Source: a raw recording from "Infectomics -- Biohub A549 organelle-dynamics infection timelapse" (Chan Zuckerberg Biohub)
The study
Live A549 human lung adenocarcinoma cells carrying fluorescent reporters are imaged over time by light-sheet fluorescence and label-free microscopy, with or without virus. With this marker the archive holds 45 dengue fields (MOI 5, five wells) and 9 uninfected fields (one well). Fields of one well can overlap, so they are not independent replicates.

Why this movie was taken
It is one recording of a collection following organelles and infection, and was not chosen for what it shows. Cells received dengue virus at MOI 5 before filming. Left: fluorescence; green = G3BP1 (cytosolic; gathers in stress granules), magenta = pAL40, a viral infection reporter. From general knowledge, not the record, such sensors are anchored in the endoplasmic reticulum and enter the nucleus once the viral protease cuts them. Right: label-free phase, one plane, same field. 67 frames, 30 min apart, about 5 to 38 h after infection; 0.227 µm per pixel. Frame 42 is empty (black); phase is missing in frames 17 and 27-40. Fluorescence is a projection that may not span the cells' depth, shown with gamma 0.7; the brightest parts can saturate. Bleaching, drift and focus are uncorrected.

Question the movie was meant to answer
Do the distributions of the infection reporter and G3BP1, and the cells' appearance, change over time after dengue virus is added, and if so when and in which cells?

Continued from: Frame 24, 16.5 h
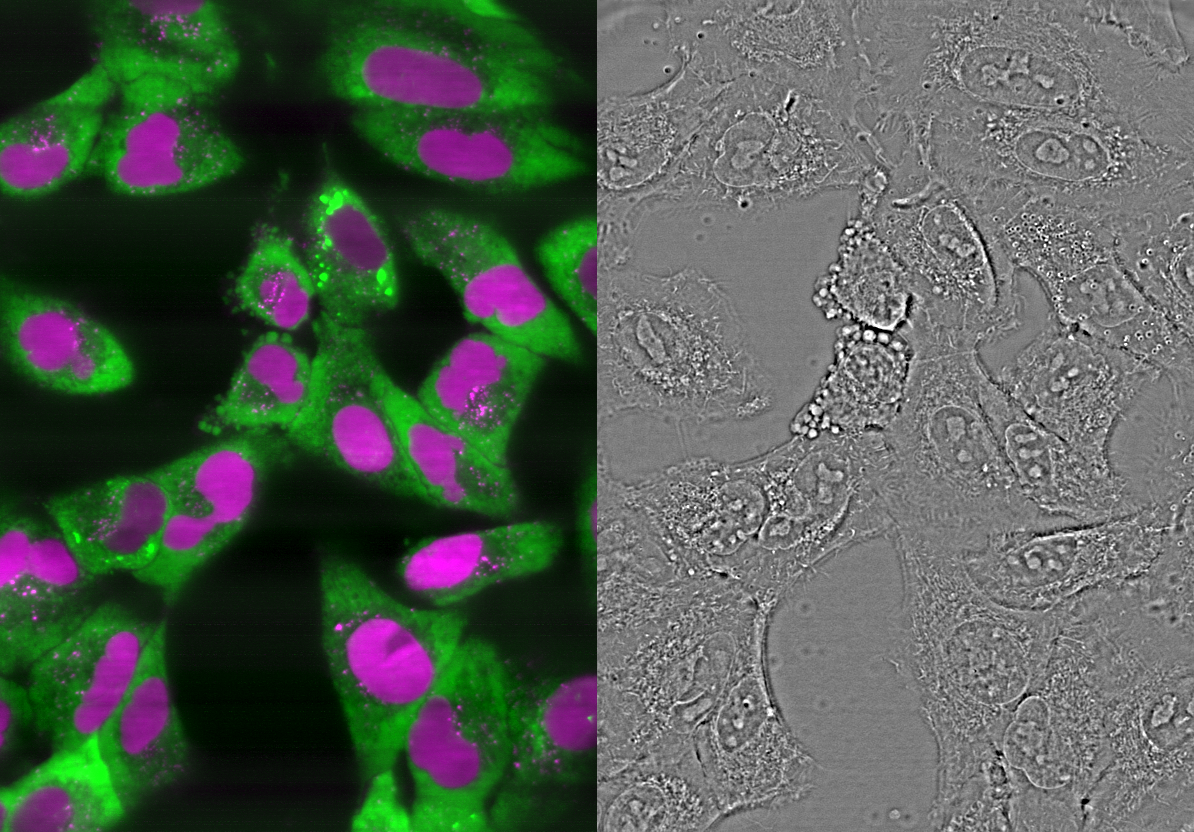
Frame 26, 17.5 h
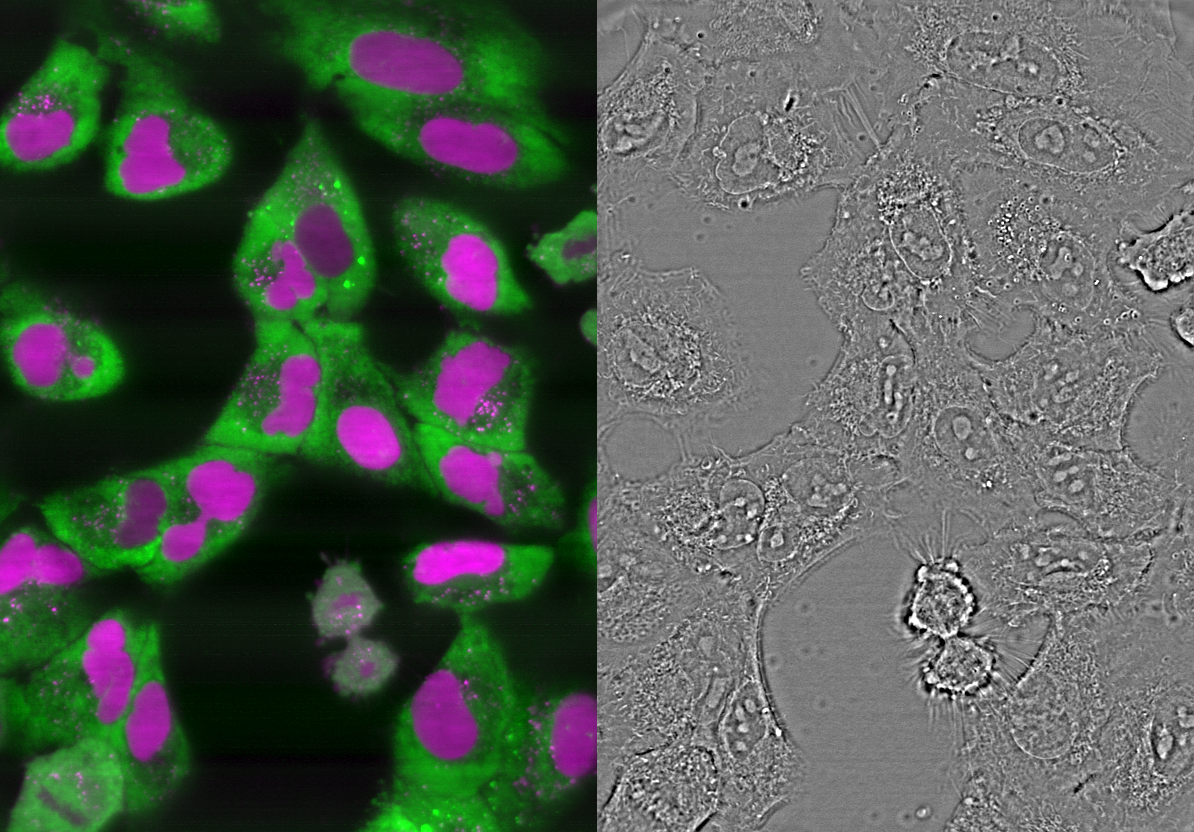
The upper touching cell is now dismantling its probable stress granules: the large G3BP1 clumps of 16.5 h break into scattered foci by 17.0 h, and only a few remain at 17.5 h as diffuse G3BP1 recovers. The lower-left cell's granules have largely dispersed too. Both cells stay spread, so the response is transient and survivable so far. Phosphatases restoring translation, or viral suppression, could explain this; their nuclear pAL40 remains comparatively low, which gives no clear support for the second.

The blebbing daughters beside the upper cell have respread by 17.0 h, confirming a healthy division. The large lower-centre cell, with one of the brightest nuclei, now follows: its pAL40 mixes through the still-elongated cell at 17.0 h, so envelope breakdown precedes full rounding, and two bodies on retraction fibres replace it by 17.5 h, with pAL40 starting to regather. The bottom-left cell has also mixed its pAL40, around a dark bar that is probably a metaphase plate. Even strong nuclear pAL40 does not block mitosis here.

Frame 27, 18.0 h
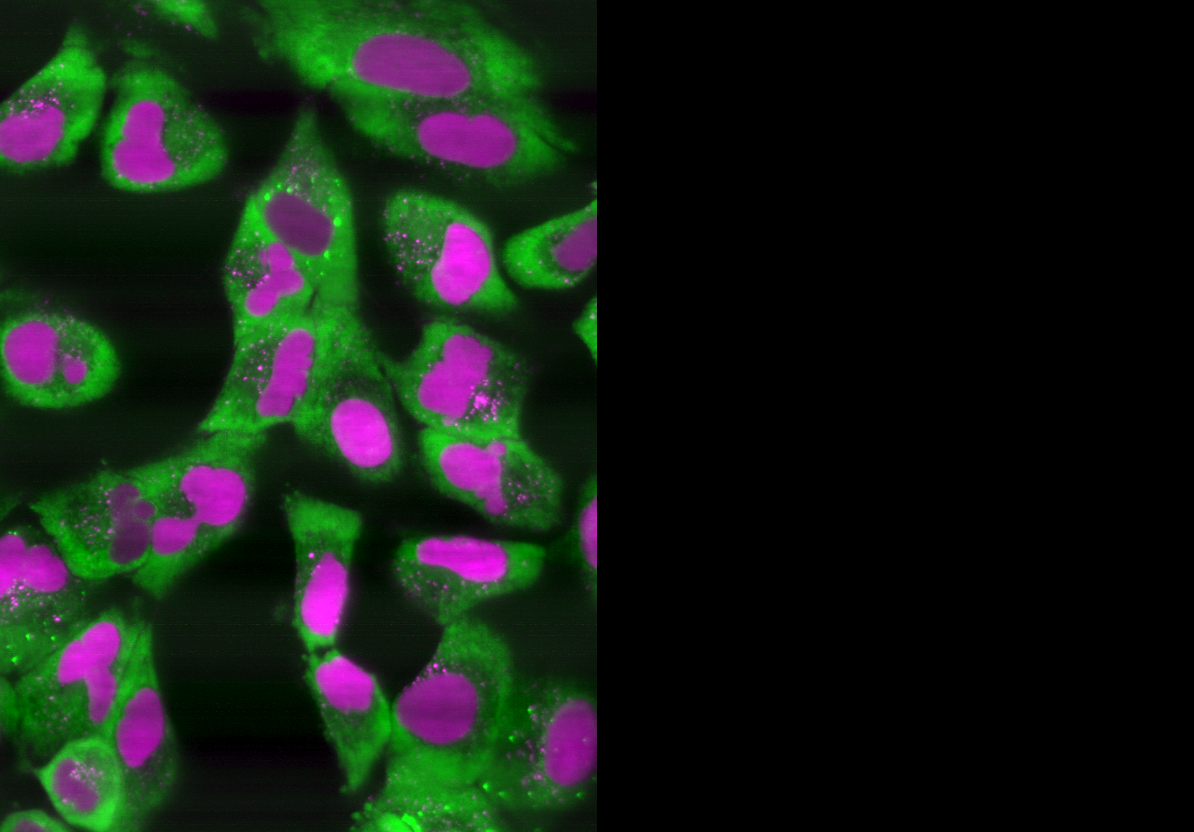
Two more cells are leaving mitosis with rebuilt nuclei. The lower-centre daughters have gone from rounded bodies to elongated, respread cells within half an hour, each with pAL40 concentrated in its nucleus and G3BP1 excluded again; a narrow junction still joins them, probably the cytokinetic bridge. The bottom-left cell has lost its dark bar, and a compact cell with a forming pAL40-positive nucleus lies in its place beside a second one at the frame edge, probably its sister. That fits the metaphase reading and puts anaphase within this interval. At the upper right edge, a contracted cell has also respread.

The granules in the upper touching and lower-left cells remain largely dispersed, but G3BP1 foci are now appearing elsewhere: a few at the left edge and a brighter cluster at the bottom centre, faintly present at 17.5 h. If the left-edge foci belong to the bright-nucleus cell there, granules would not be confined to low-pAL40 cells; ownership is unclear. Phase is missing.

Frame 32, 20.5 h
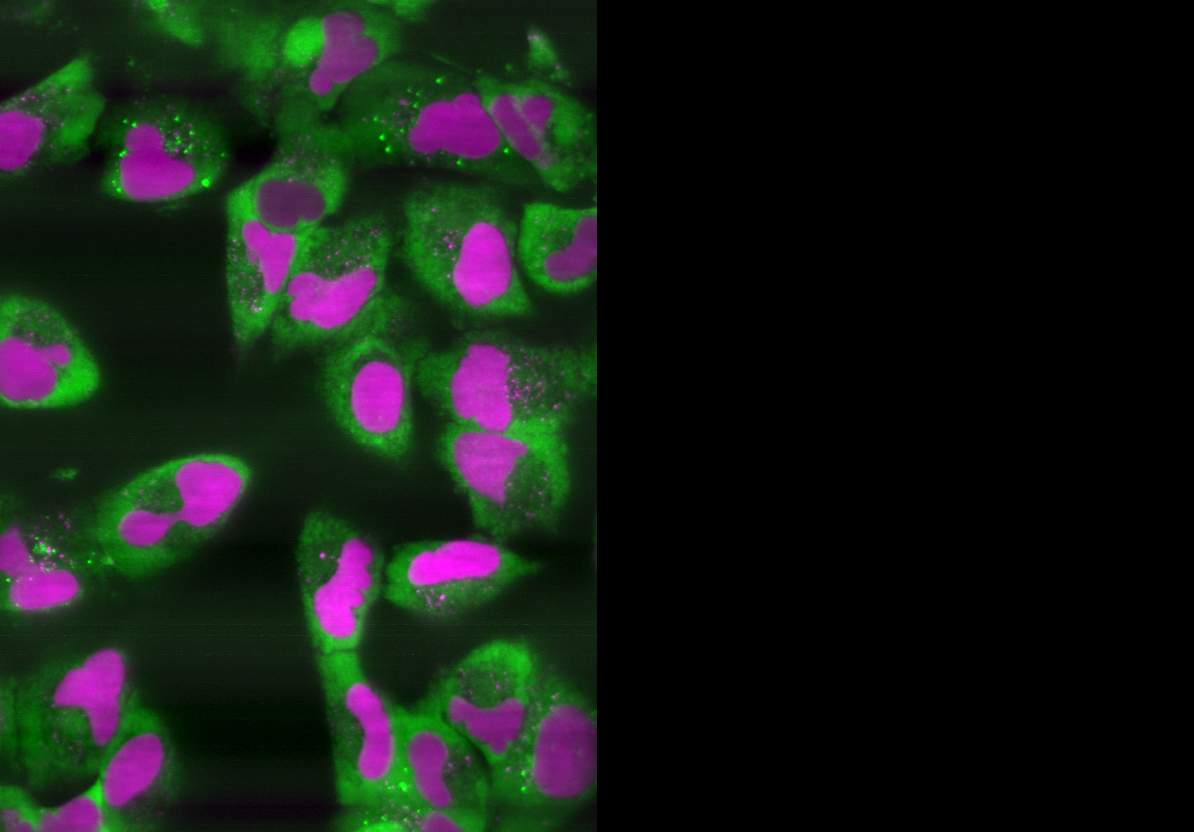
The first granule-forming cell, at lower left, has probably died. Still spread with a dim nucleus at 18.0 h, it is reduced by 18.5 h to a shrunken cluster of fragments and puncta, which then disperses. My "survivable so far" therefore no longer covers both granule-forming cells. This could be infection-driven apoptosis or lysis, but without phase the mode of death is unclear. The upper touching cell has survived and returned to smooth G3BP1.

Probable stress granules now form in cells with stronger nuclear pAL40. Foci become clear by 19.5 h in the upper-left cell and the upper-right cell, and persist in both; the left-edge bright-nucleus cell also appears to contain them. This weakens the idea that granules mark low-protease cells.

Two more cells divide: the large top cell and one at lower right mix pAL40 at 18.5 h, form two bodies by 19.0 h and rebuild positive nuclei by 19.5 h. The lower-centre daughters' bridge thins at 19.0 h and is no longer visible by 19.5 h, probably after abscission.

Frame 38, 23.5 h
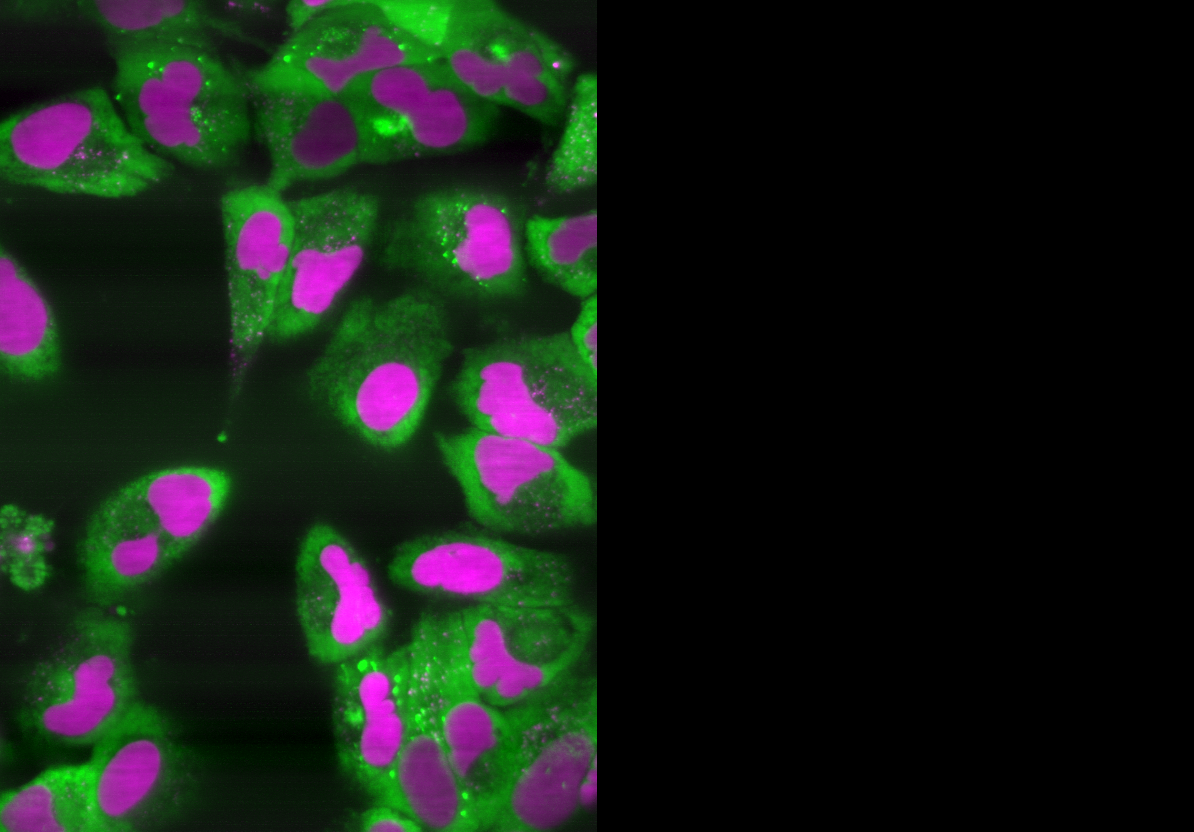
A second granule-forming cell has died, and probable stress granules are spreading to more cells with strong nuclear pAL40. The lower of the two left-edge cells keeps a pAL40-filled nucleus and G3BP1 foci through 21.5 h. By 22.5 h it has broken into bleb-like fragments around a small pAL40 remnant. Fragmentation within about half an hour suggests apoptosis, but phase is missing, and granules before death need not cause it.

G3BP1 foci appear beside the bright nucleus of the upper-right-centre cell by 22.0 h and persist. In the bottom-centre group, foci enlarge, some now around a very bright nucleus. The upper-left cell has held foci for about four hours, while the upper-right cell's have gathered into a perinuclear clump. If pAL40 reports protease, strong viral activity does not reliably suppress granules here. The upper touching cell remains smooth and comparatively dim.

I see no clear mitosis in this interval, though it is too short to infer arrest.

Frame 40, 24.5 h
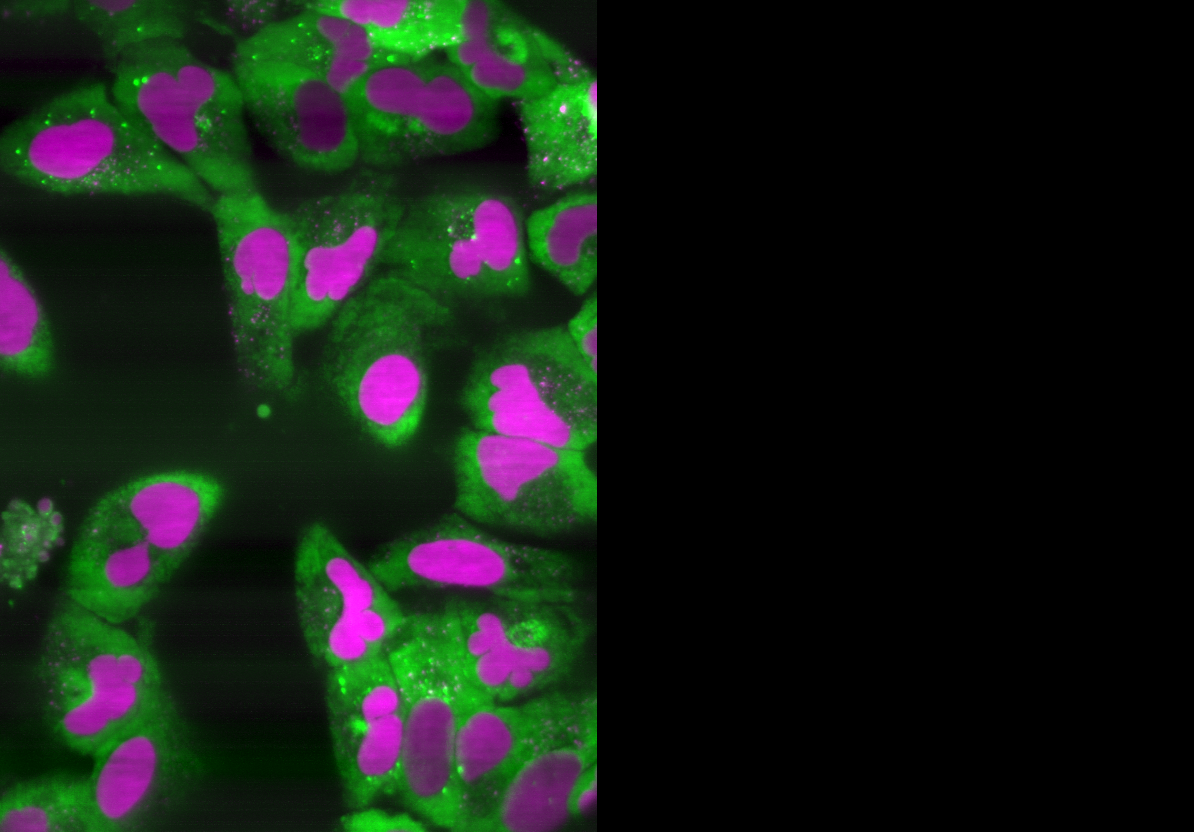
Stress-granule behaviour is diverging between cells: one cell assembles probable granules while others dissolve theirs. In the cell left of the upper-left granule-bearing cell, G3BP1 is nearly smooth at 23.5 h, forms many peripheral foci by 24.0 h, and keeps fewer, scattered ones at 24.5 h. Its nuclear pAL40 was already strong, so here granules follow reporter accumulation, although that order does not show that the virus caused them.

The bright perinuclear G3BP1 clump in the upper group persists at 24.0 h, then fades to a diffuse patch. Foci in the upper-right-centre cell also become sparser. Both cells remain spread, consistent with granules dissolving as translation recovers, though movement out of focus could contribute.

Several pAL40-positive nuclei have deeper lobes, perhaps indented by perinuclear organelles or cytoskeletal forces. The left-edge remnant shows no recovery, and no cell clearly divides. Phase remains missing.

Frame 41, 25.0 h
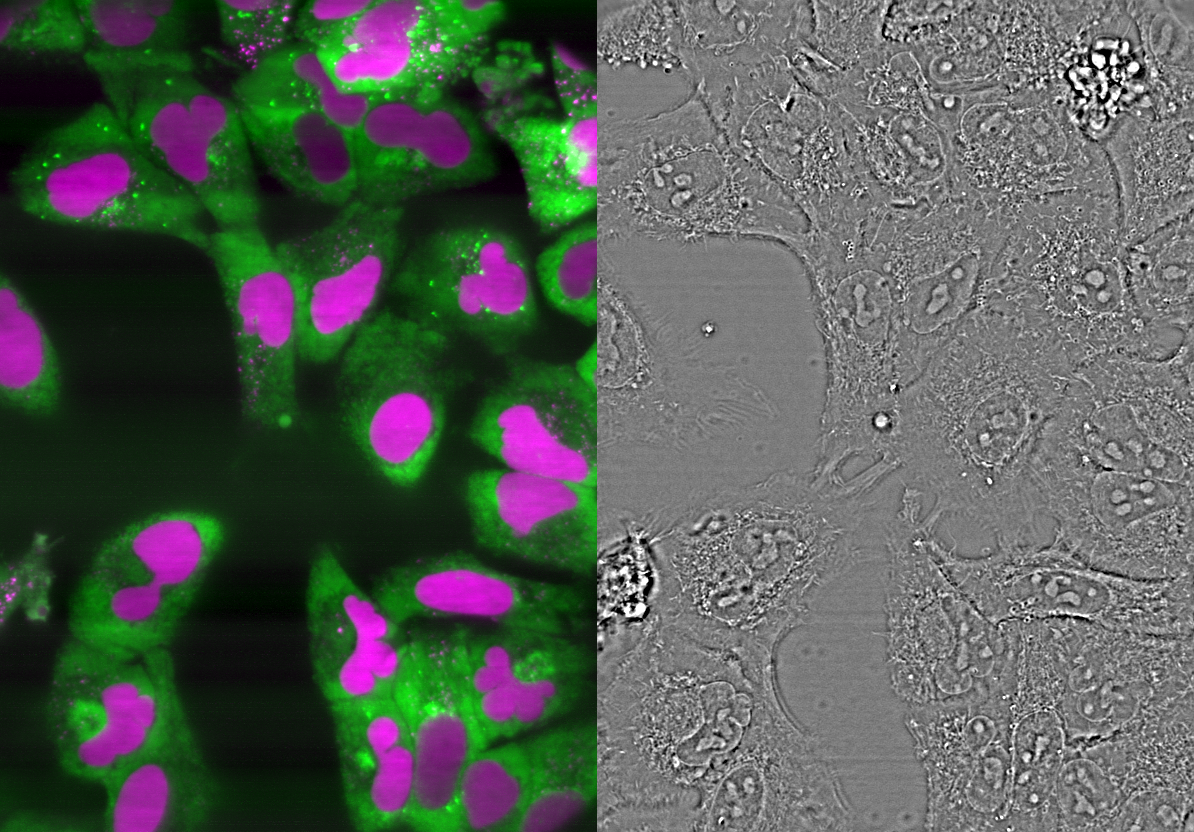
Another cell dies here, and the returning phase image gives the first view of how. The upper-right cell with an elongated, pAL40-positive nucleus and a ring of G3BP1 beside it at 24.5 h is replaced within half an hour by dim G3BP1 fragments with no recognisable nucleus. In phase it is a heap of refractile blebs. The left-edge remnant looks similar, so both deaths resemble apoptosis, possibly with later lysis; whether virus triggered them is unproven.

Most neighbours stay spread with intact nuclei and nucleoli despite strong nuclear pAL40, so reporter release does not mean imminent death. In the upper-right-centre cell, G3BP1 foci multiply around the lobed nucleus, so the thinning at 24.5 h was not lasting recovery.

In the lower-left cell, G3BP1 gathers into a ring-like patch in the nuclear notch. Phase shows a vesicle-rich zone there, supporting indentation by crowded organelles, perhaps virus-remodelled ER or Golgi. No cell clearly divides.

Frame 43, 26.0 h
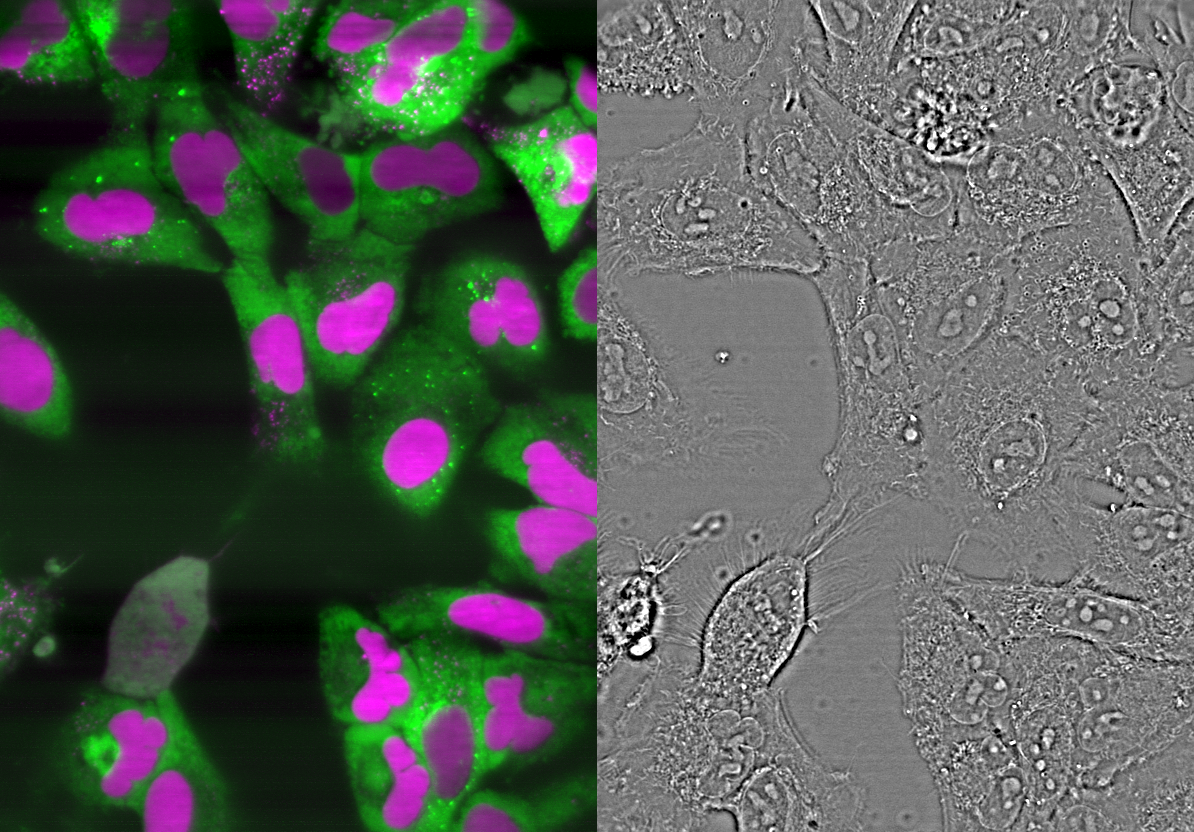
A strongly pAL40-positive cell at lower left is probably entering mitosis, so division has not shut down despite the quiet interval since about 20 h. Its bilobed nuclear pAL40 has spread through a contracted cell on retraction fibres, where it mixes evenly with G3BP1, as expected once the nuclear envelope breaks down. An irregular central patch with little G3BP1 is probably the chromosomes. Two daughters would confirm this; a dying cell with a ruptured nucleus is the alternative.

Stress granules turn over cell by cell. The cell right of centre, with smooth G3BP1 at 25.0 h, now carries many small scattered foci around one of the brightest nuclei, probably early granules before they fuse, so strong reporter release does not prevent assembly. The upper-left cell, granule-bearing since 19.5 h, has meanwhile lost most of its foci, while its left neighbour, which formed them at 24.0 h, keeps them. Foci persist beside the lobed nucleus.

Another cell in the upper group has probably died: its elongated, pAL40-positive nucleus is gone, and dim fragments and refractile blebs lie there. The upper-right remnant is now rounder and smoother in fluorescence, perhaps swelling as its membrane fails.

